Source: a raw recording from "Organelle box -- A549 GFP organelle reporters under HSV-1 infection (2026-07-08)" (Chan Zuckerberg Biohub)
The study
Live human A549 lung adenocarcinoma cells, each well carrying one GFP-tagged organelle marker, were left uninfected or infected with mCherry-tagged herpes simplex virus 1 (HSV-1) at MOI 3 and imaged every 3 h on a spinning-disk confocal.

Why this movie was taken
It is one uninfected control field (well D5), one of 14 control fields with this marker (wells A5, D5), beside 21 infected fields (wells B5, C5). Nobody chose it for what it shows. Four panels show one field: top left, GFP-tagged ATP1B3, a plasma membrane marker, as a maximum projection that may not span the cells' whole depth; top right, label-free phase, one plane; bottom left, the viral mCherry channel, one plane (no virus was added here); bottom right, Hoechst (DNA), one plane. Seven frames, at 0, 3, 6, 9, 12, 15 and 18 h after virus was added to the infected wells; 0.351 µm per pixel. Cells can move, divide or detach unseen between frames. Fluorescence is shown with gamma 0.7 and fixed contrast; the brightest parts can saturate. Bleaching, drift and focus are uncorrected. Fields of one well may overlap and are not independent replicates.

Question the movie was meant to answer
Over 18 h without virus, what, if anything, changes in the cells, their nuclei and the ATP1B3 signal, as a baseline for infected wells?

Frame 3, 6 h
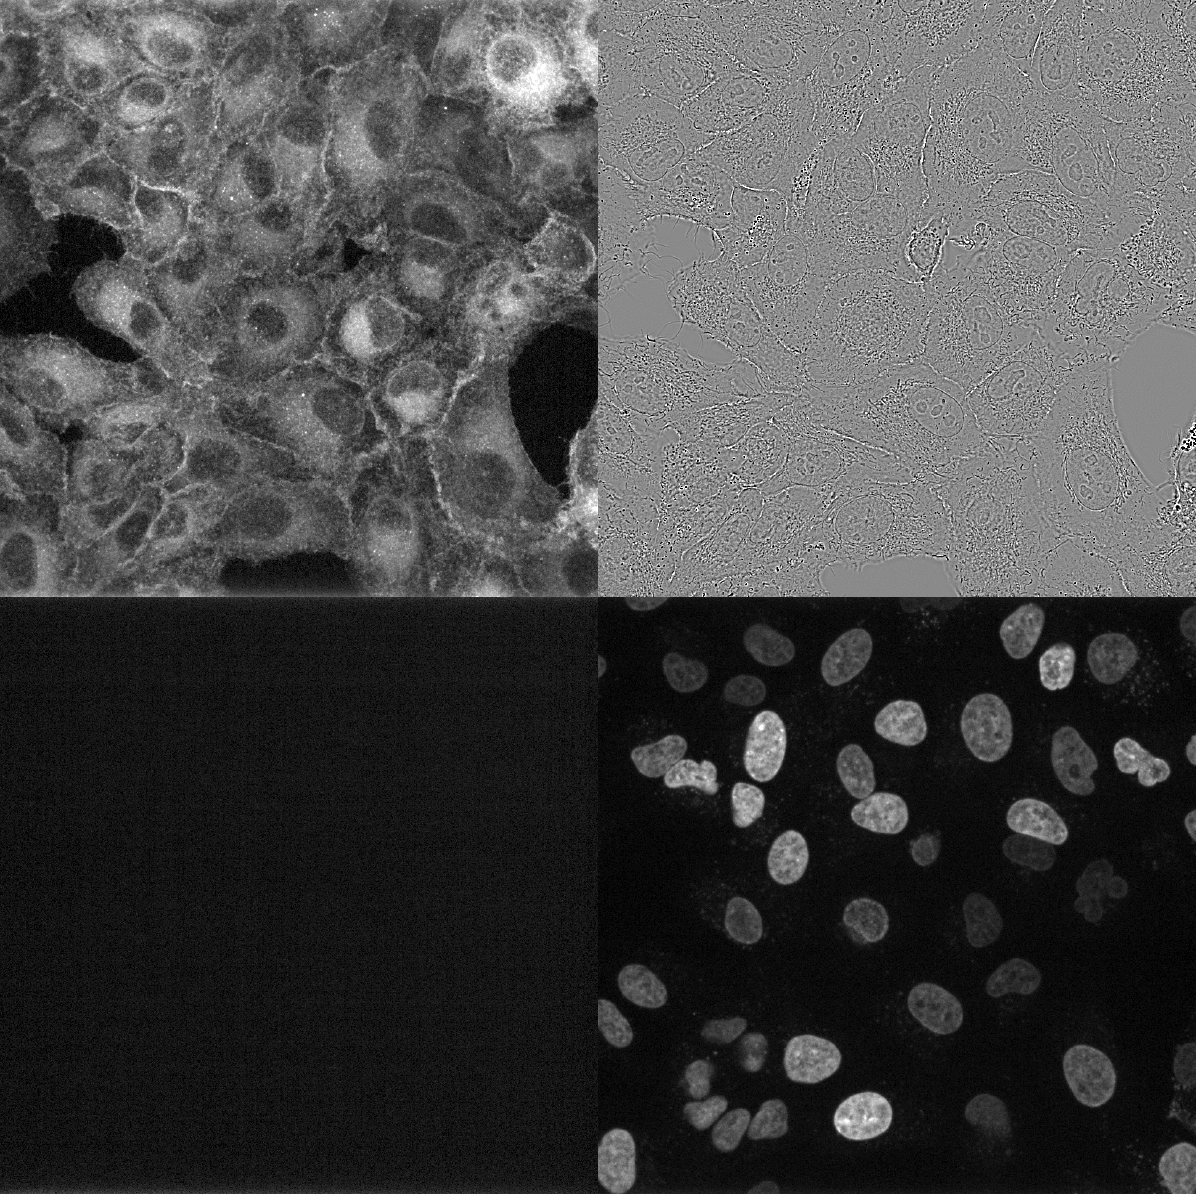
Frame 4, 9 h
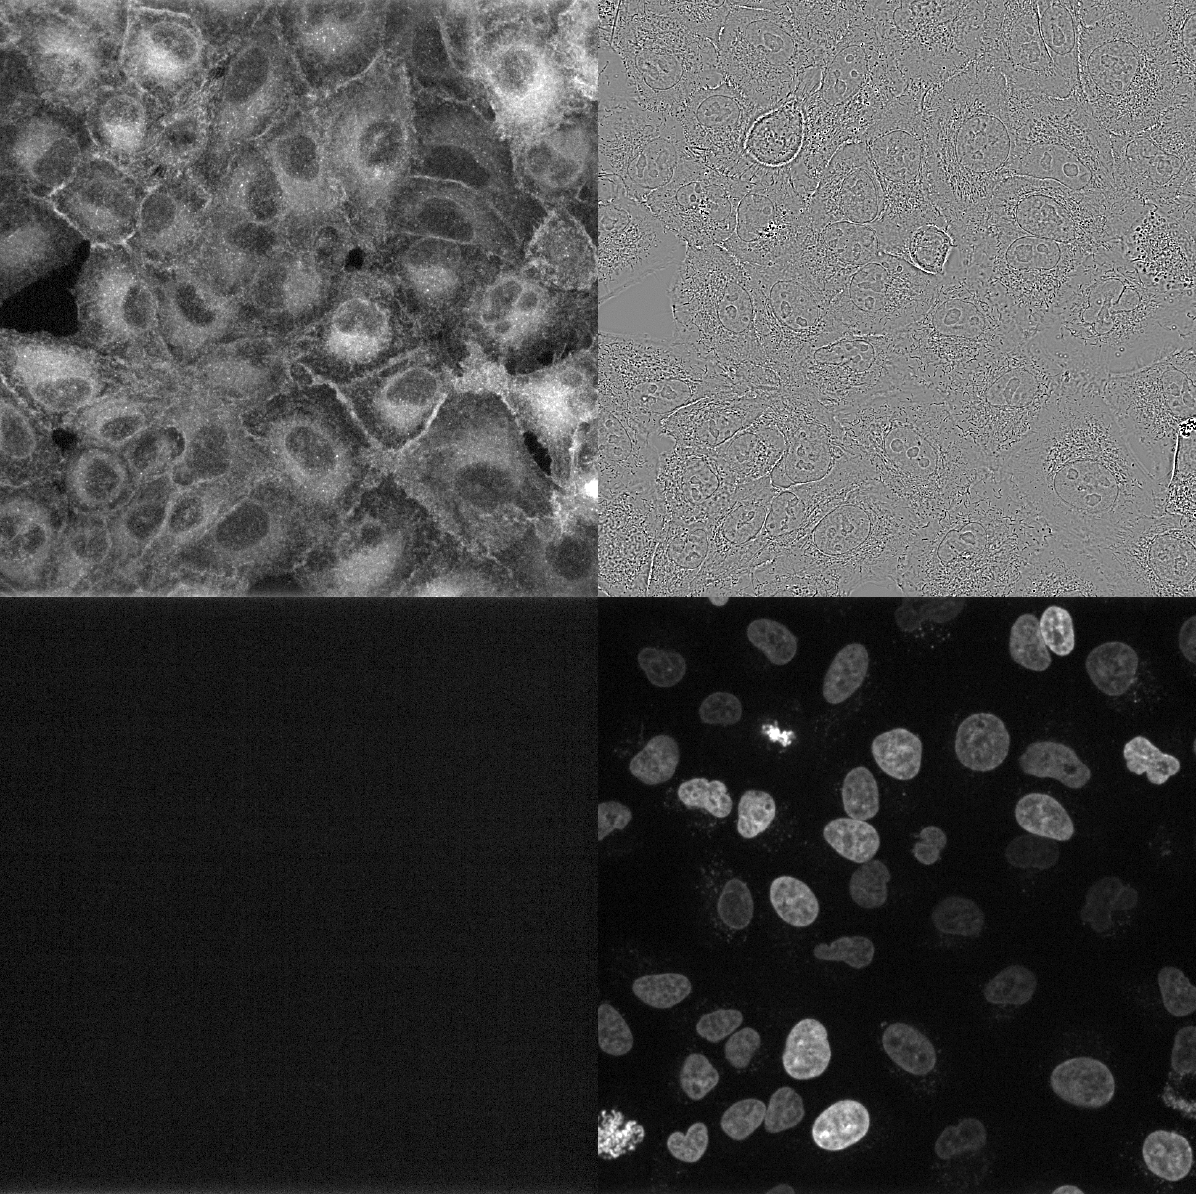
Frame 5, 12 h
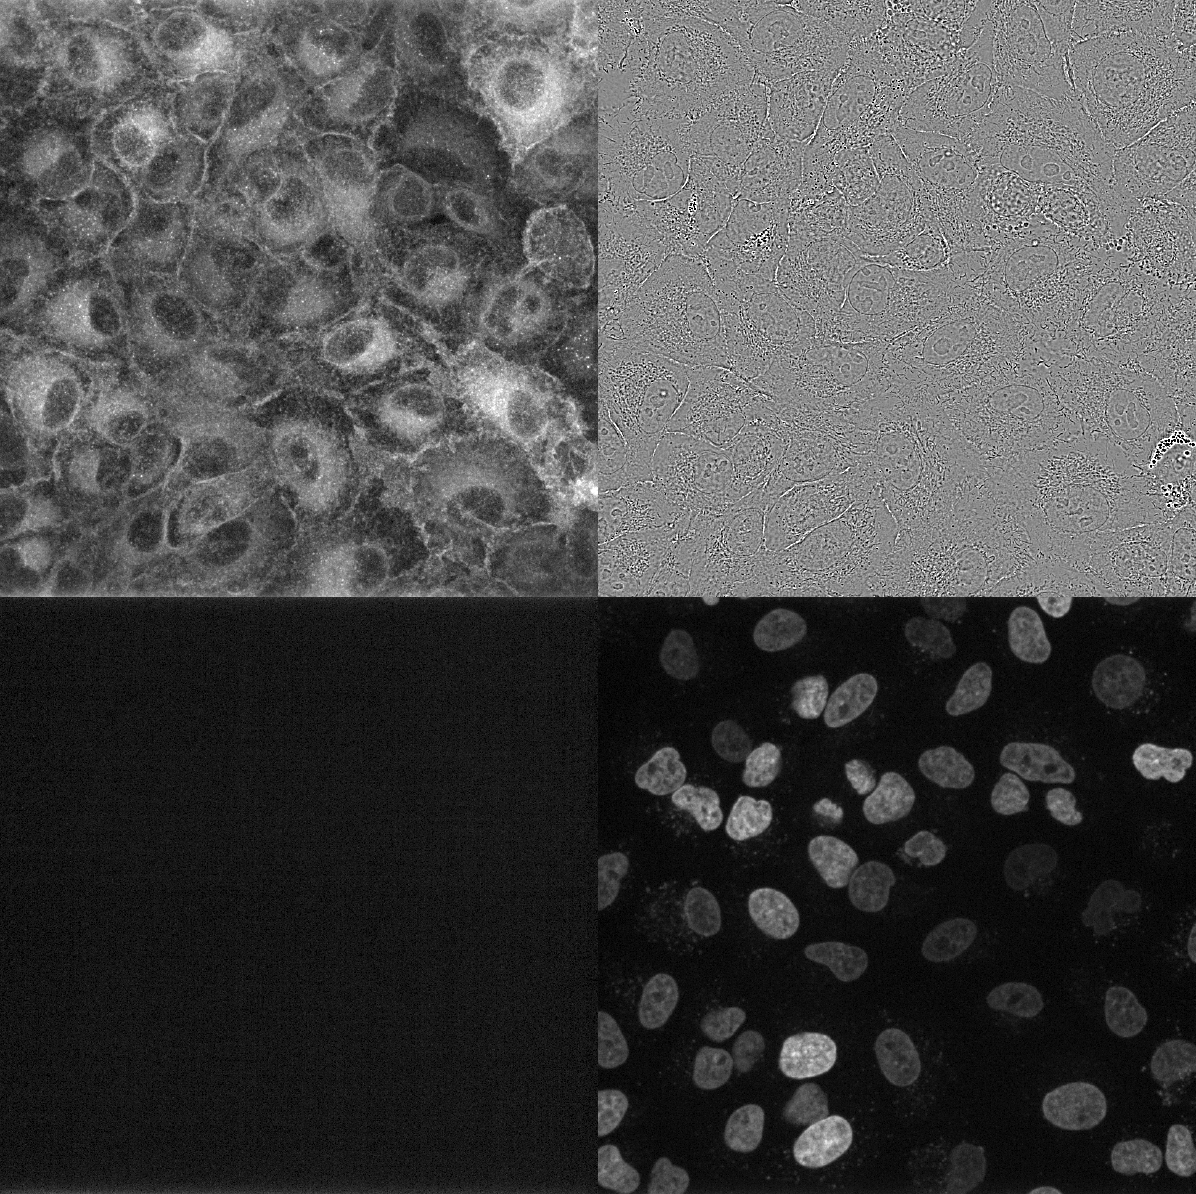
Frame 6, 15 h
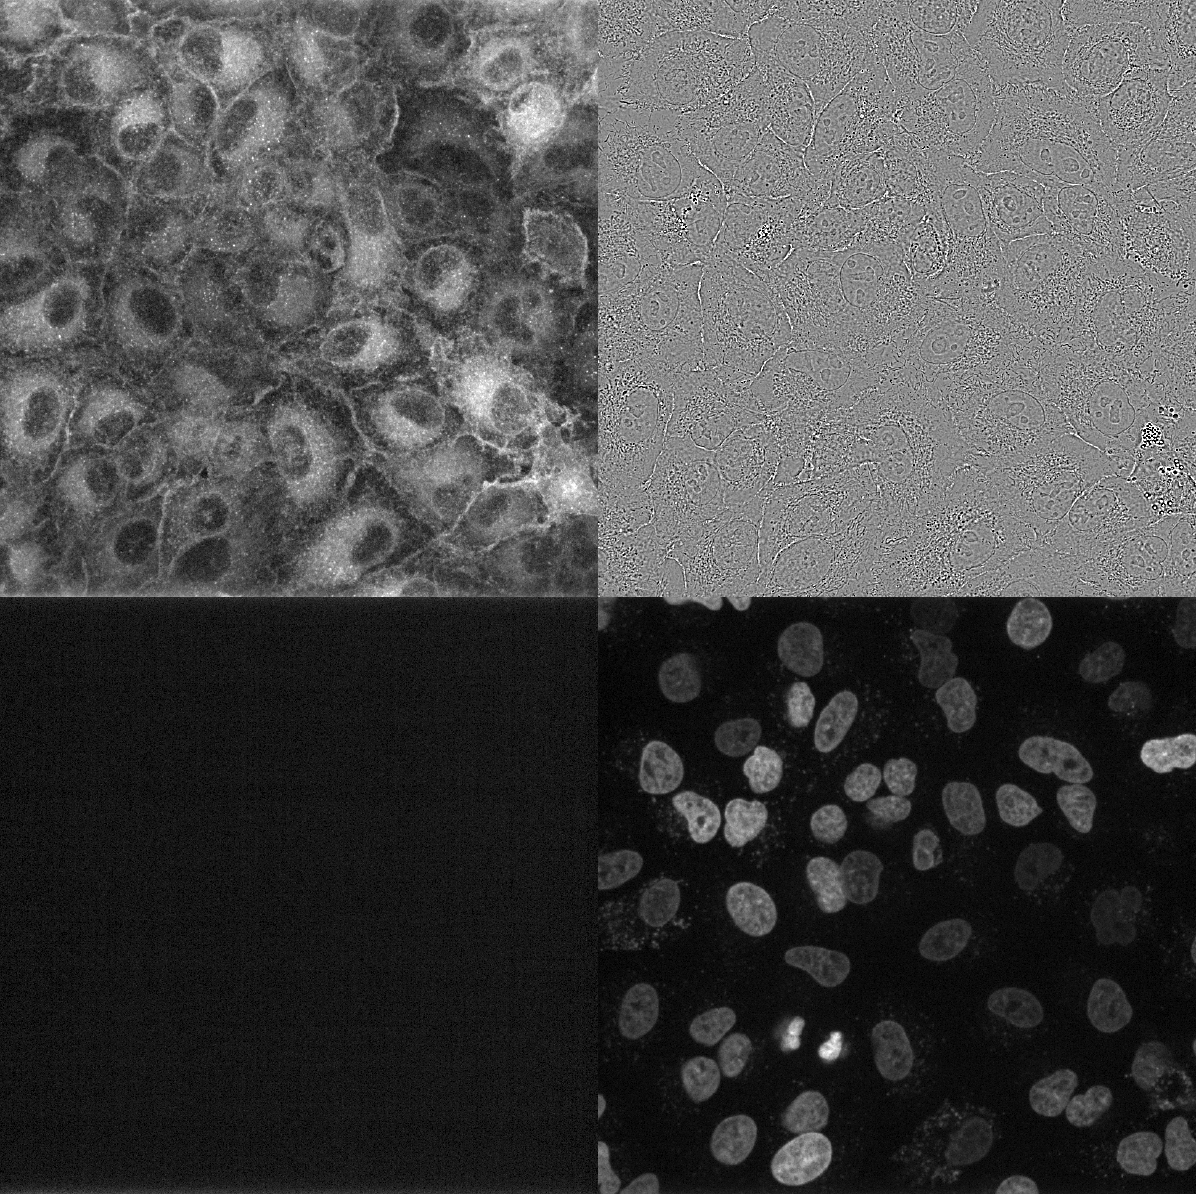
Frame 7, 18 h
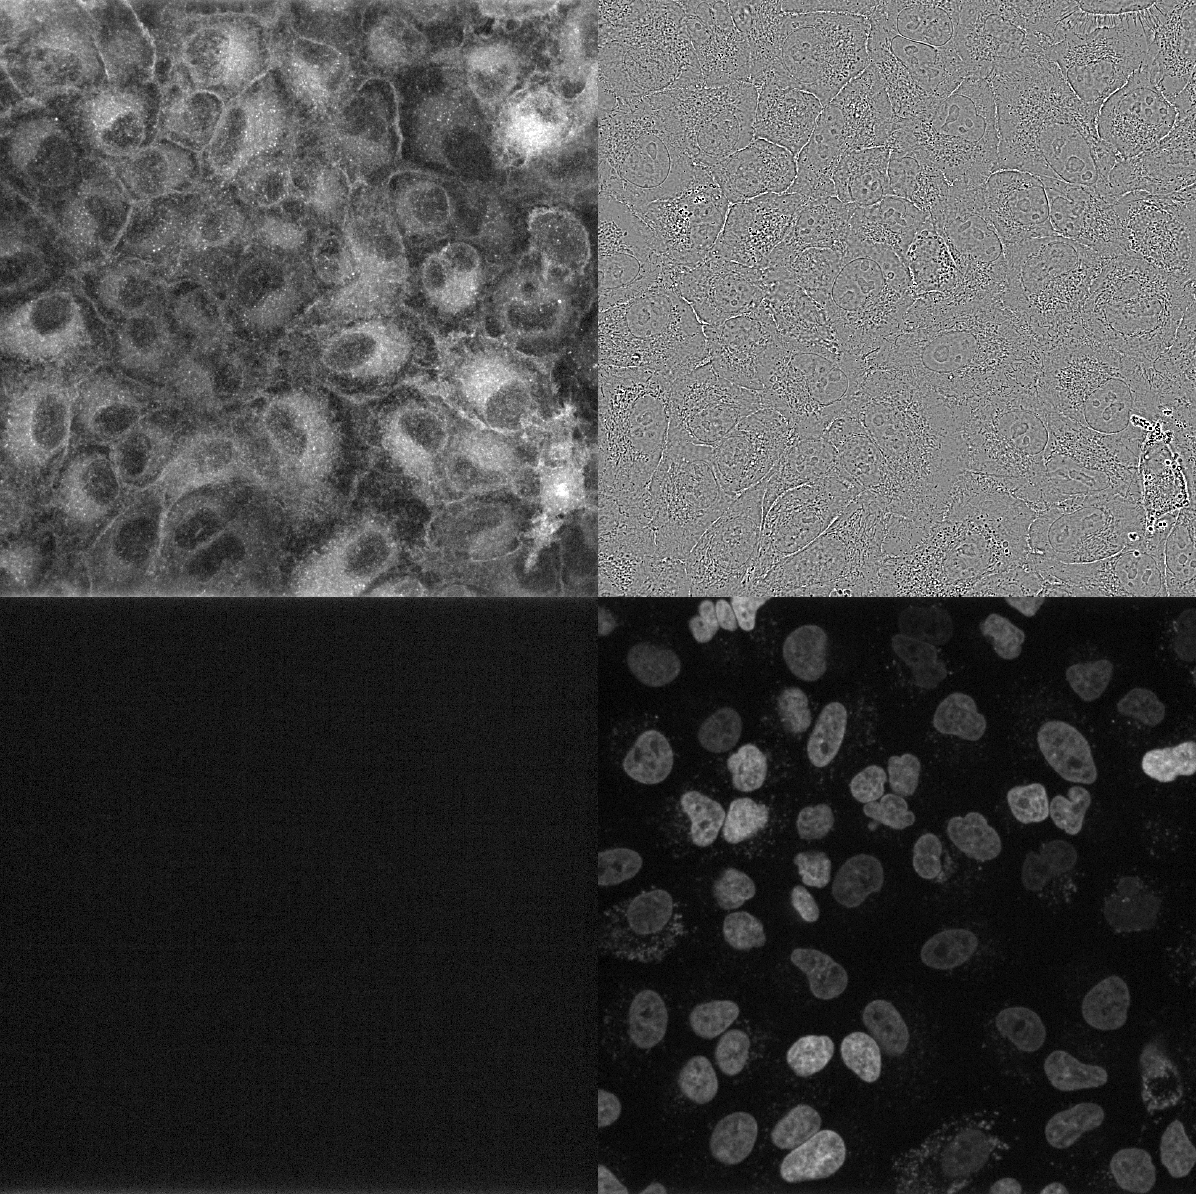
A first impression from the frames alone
Extranuclear Hoechst puncta accumulate without virus. Seen: Hoechst-positive dots outside nuclei become several times denser, mostly from 6 h, and the notes record a rise in three other control fields. Known: Hoechst can label mitochondrial nucleoids, trapped lysosomal dye, ingested DNA or mycoplasma. Inference: live dye is being redistributed, or cytoplasmic DNA is accumulating. The clustering around dim nuclei suggests that some cells partition the dye differently. In infected wells this could be mistaken for leaked or viral DNA.

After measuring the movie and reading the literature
DNA-dye dots build up outside uninfected nuclei
In all four uninfected fields measured, faint dots of the DNA dye Hoechst outside the nuclei became two to five times denser over 18 hours; what they are was not tested, though slow movement of the live dye into cell compartments is the likeliest cause.

What cannot be tested here comes first: these wells carry no lysosome or mitochondrial marker, no unstained well, no mycoplasma test and no Hoechst z-stack. The dots are seen; their identity and cause are inferred.

Hoechst is used in this dataset to mark nuclei. In uninfected field D5_6 it also marks small dots in the cytoplasm. With brightness linearised and negative peaks subtracted, their density rises from 30 to 129 per 10,000 µm² between 0 and 18 h. It rises at 6 h, dips at 9 h and levels off at 15-18 h. Open gaps contain no spots and nuclear sharpness does not drift. The Hoechst panel is one plane, not a projection or average, so projection cannot create the dots, but one plane can miss or catch more cytoplasm as cells crowd, and this may explain dips and part of the rise.

All four control fields measured, from two wells, rise 2.1- to 4.7-fold. Two infected fields rise 2.3- to 3.0-fold per area, but cell area shrinks and dots per nuclear object do not rise overall. Virus is not needed for the dots.

The first reader's partition idea is not established. Nuclear median falls 40%, yet summed nuclear signal falls 9% while nuclear objects increase, so dilution by division may explain most dimming. Two hand-picked cells do dim, and their puncta area grows to nearly 10% of the surrounding ring. But negative peaks grow there too, net spot density does not rise in one of them, and in that cell the nucleus dims about 6 h before the puncta jump. In 0 of 4 control fields at 18 h are dots commoner around dim nuclei; in one they are commoner around bright ones. The mask under-counts the densest cells, so a rare class is not excluded.

The likeliest account, about 65%, is slow accumulation of live Hoechst in endolysosomes or mitochondrial nucleoids, from nuclei or from leftover dye in the medium. Weak fluorescence of multiply protonated Hoechst (PMC7674423) counts against simple acid trapping. Cytoplasmic DNA, autofluorescence, sampling and mycoplasma remain open.

The record has no paper and mentions neither dots nor staining protocol. The nearest work opened shows a ruthenium DNA dye moving from nucleus to mitochondrial DNA (PMC10711558). What is left is a modest baseline: in the infected wells of this experiment, extranuclear Hoechst dots alone should not be read as viral or leaked DNA.

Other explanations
Exclusive shares of the remaining 35%:
1. Real gain of cytoplasmic, autophagic or ingested DNA, or a stress response to dye and light: about 13%. For: puncta-rich object at the right edge at 0 h. Against: gradual rise in every control field. Untested.
2. Blue/green autofluorescence or photoproduct: about 9%. For: GFP enrichment at dots; slight mCherry-panel enrichment at some times (main, 12 h: 0.23 vs 0.08 ± 0.05 sd). Against: little at 18 h (0.18 vs 0.11 ± 0.07). Untested without an unstained well.
3. Sampling: one Hoechst plane cutting more cytoplasm as cells crowd and change height: about 9%. For: dips at 9 h (main) and 12 h (A5_0), crowding in controls. Against: flat nuclear sharpness, 4 of 4 rise. Not excluded without z-stacks.
4. Mycoplasma: about 4%. Against: no spots in open gaps, polarised perinuclear position. No test.
Mitochondrial nucleoids (about 25%) compete with endolysosomes inside the best explanation: many small dots fit nucleoids, late clumps fit them less well.

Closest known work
Nearest opened: PMC10711558 (passages): a ruthenium DNA dye moves from nucleus to mitochondrial DNA within 3 h in fresh medium via ABC transporters in HeLa cells. Same: later cytoplasmic labelling by a live DNA dye. Differs: dye, cells, organelle demonstrated; Hoechst only a co-stain there. Left as new here: only a measured 18 h time course of Hoechst dots in four uninfected A549 fields.
Others opened (passages):
- PMC7674423: Hoechst 33342 protonation and transport in bacteria and liposomes; no mammalian dots.
- PMC4916289: Hoechst passes from labelled to unlabelled stem cells; no dots found in passages.
- PMC11468280: long live imaging with Hoechst; passages returned show no dots.
- PMC6952905: mycoplasma detection, extranuclear DNA-dye signal as a confounder.
- PMC5097359: dye efflux in glioma cells.
- PMC6123973: toxicity of long Hoechst exposure.
- PMC10082775: mitochondrial nucleoids, no match for Hoechst or DAPI.
Not opened: PMC2234429 (Hoechst side population in A549). No search hit described this time course; searches cover titles and abstracts only.

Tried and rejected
- Dots concentrated around dim nuclei: not found in 4 of 4 controls, two masks; densest cells under-counted.
- Nuclear masks: the first swallowed dense puncta; a second dropped some nuclei and its printed output was lost, discarded; the third still merges some puncta.
- Raw mCherry-panel spot counts (about 1400-1570, mostly camera noise) are not a usable noise control; only enrichment at Hoechst spots was used.
- Virus as the sole cause: rejected, because dots rise in wells given no virus. Fold rises overlap (controls 2.1-4.7x, infected 2.3-3.0x per area), so controls are not uniformly stronger.

